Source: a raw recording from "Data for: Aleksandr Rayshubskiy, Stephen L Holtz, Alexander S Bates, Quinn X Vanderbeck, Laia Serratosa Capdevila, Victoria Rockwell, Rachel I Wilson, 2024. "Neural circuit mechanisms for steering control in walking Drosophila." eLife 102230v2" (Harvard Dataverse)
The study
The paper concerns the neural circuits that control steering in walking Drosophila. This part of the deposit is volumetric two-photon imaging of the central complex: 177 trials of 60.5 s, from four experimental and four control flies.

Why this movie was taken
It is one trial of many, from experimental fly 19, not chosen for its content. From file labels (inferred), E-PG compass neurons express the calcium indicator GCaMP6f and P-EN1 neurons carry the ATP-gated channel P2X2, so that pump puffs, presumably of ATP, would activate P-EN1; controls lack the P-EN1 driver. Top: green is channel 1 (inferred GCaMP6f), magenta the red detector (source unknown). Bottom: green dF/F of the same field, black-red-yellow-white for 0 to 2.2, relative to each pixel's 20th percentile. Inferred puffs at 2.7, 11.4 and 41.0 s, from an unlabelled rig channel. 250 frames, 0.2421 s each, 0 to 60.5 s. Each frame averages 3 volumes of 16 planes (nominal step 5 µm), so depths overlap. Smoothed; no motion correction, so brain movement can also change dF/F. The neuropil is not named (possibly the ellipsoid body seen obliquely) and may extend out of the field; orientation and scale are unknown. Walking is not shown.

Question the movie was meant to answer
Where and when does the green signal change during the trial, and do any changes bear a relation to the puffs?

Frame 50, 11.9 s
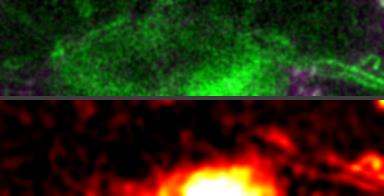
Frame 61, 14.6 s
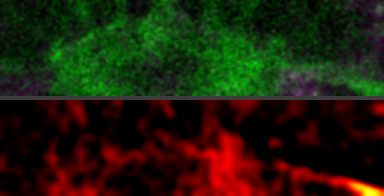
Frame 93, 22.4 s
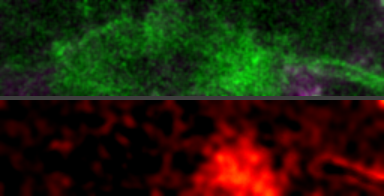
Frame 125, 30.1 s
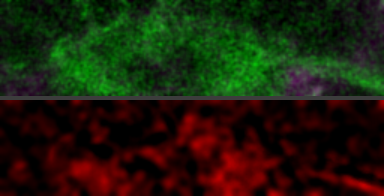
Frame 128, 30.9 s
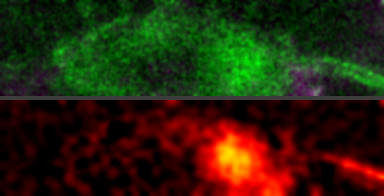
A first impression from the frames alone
Two puffs begin with the E-PG bump on the same flank but end oppositely. Notes record the bump on the original flank before both puffs. After 11.4 s, E-PG activity bursts across the edge, empties the original flank and settles for a long time on the flank nearest the neighbouring process. After 41.0 s, the burst stays nearer the original flank and activity is back there by 43.5 s. Flank of origin alone therefore cannot decide the outcome, which weakens the suggestion in note 16. Candidates are finer bump position (before the third puff it had just moved between arc and flank), drive strength, sensory cues, or walking. The first two puffs came during a mobile period and the third after a long period with lulls. In a ring attractor this would be a threshold between escape and return, but that is inference from two events.

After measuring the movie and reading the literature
Compass sometimes returns after a chemical nudge
Two chemical puffs given while a fly's compass signal sat on the same side of its ring ended differently: after one the signal crossed over and stayed, after the other it moved part-way and came back in about two seconds, a mix of outcomes the source paper already reports.

What cannot be tested comes first: the movie has no walking, puff dose or pipette position, so why the two puffs ended differently is unknown. Two events cannot establish a rule.

What is seen: E-PG compass neurons carry one bump of activity round a ring. It sat on the left flank before both the second and third puffs, at about 171 and 164 deg. After the second, the left flank emptied and activity moved to the right, where it mostly stayed until about 37.5 s. After the third, activity brightened along the bottom edge, scarcely reached the right flank and was back about 2.4 s later. The outcomes survive in-plane registration.

The events are not matched. The third displacement was smaller, and the brain rose 5-6 pixels during it, exposing more of the cropped lower edge. Each frame averages many depths, and a depth shift cannot be corrected. These could change the measured jump size; they are unlikely to exchange the flanks. In the last half second the second-puff bump was 18-37 deg nearer the bottom, a difference that the word 'flank' hides.

That flank of origin alone does not fix the outcome is supported by these two puffs and by fly 17: of four puffs from nearly the same flank, three were followed by return in about 2 s and one was not. Fly 23 did not return after any of four puffs. The suggested threshold between escape and return is not supported: in fly 17 the three returning puffs had fully emptied one flank and filled the other.

Other measurements also go against a special effect. The bump changes sides without a puff at about 38-39 s and 51 s. After large unpuffed moves it returns in 44% of windows here and 41% in fly 17, and control fly 01 also meets the return criterion after 5 of 7 puffs if 10 s is allowed. The fixed jump site that the paper describes appears in flies 17 and 23, but not among the three puffs here (p = 0.48).

The source paper, PMC12279373, reports that its bump returned in 40% of trials, says that Figure 4C1 shows returning and non-returning trials together, and describes a variable delay. An unequal jump followed by ordinary bump movement or a compensatory turn would account for this pair, though that is inference. What is left as new is a small matched-flank comparison without a tested predictor. Testing whether starting phase matters needs all 177 trials with the walking record.

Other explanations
1. Weaker or displaced drive on puff 3 (dose, clog, pipette moving relative to the brain). For: lower peak (2.76 v 3.58), right flank little recruited, 5-6 px brain shift. Against: dose not recorded. Contributes: about 0.5; sole cause: about 0.15.
2. Ring-attractor threshold between escape and return. For: in this pair the partial jump returns, the full one stays. Against: in fly 17 three of four full flank-to-flank moves also return in about 2 s. As deciding factor: about 0.07.
3. Finer starting position. For: 18-37 deg difference in the last 0.5 s; the fly 17 exception started 10-16 deg from the three returning puffs. Against: within-window SD 3-16 deg, few events, no predictive test possible here. About 0.15.
4. Motion or cropping artefact. Rims at frames 173-178 are motion, and jump size depends on the exposed edge; the flank outcome survives registration. About 0.05 for the outcome.
5. Coincidental movement. For: two unpuffed flank changes; 24% of unpuffed windows in this movie show >60 deg moves. Against: both onsets fall within about 0.5 s of a pulse, with brightening. About 0.1 for onset; not excluded for later settling or return.

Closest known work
PMC12279373 (opened): nearest; same preparation, same mix of returning and non-returning jumps. Left as new: only the matched-flank comparison, two events here plus four in fly 17, with no tested predictor. Green et al. 2019, cited there for the PEN1-ATP jump and compensatory turn: not opened, the id I tried was not in the open collection. PMC10881393 (opened, passages): bar rotations rather than puffs; corrective turns; returning trials selected; flies standing still before FC2 stimulation took longer or were less likely to reach the goal. PMC10881397 and PMC5440168 (not opened; abstract openings only): goal-directed steering and P-EN angular-velocity integration.

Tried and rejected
First registration script failed, rerun. Bottom sectors are empty in this movie, fly 17 and the control, so strip profiles were used as a second measure. Three registration choices were compared over row limits and two ellipses; the unregistered printout was cut off. A common-target test came out against this movie and the control, for flies 17 and 23. Unpuffed windows overlap, so their percentages are descriptive; the control has only 17. Ellipses were set by eye. A guessed id for an older P-EN paper was an unrelated article.

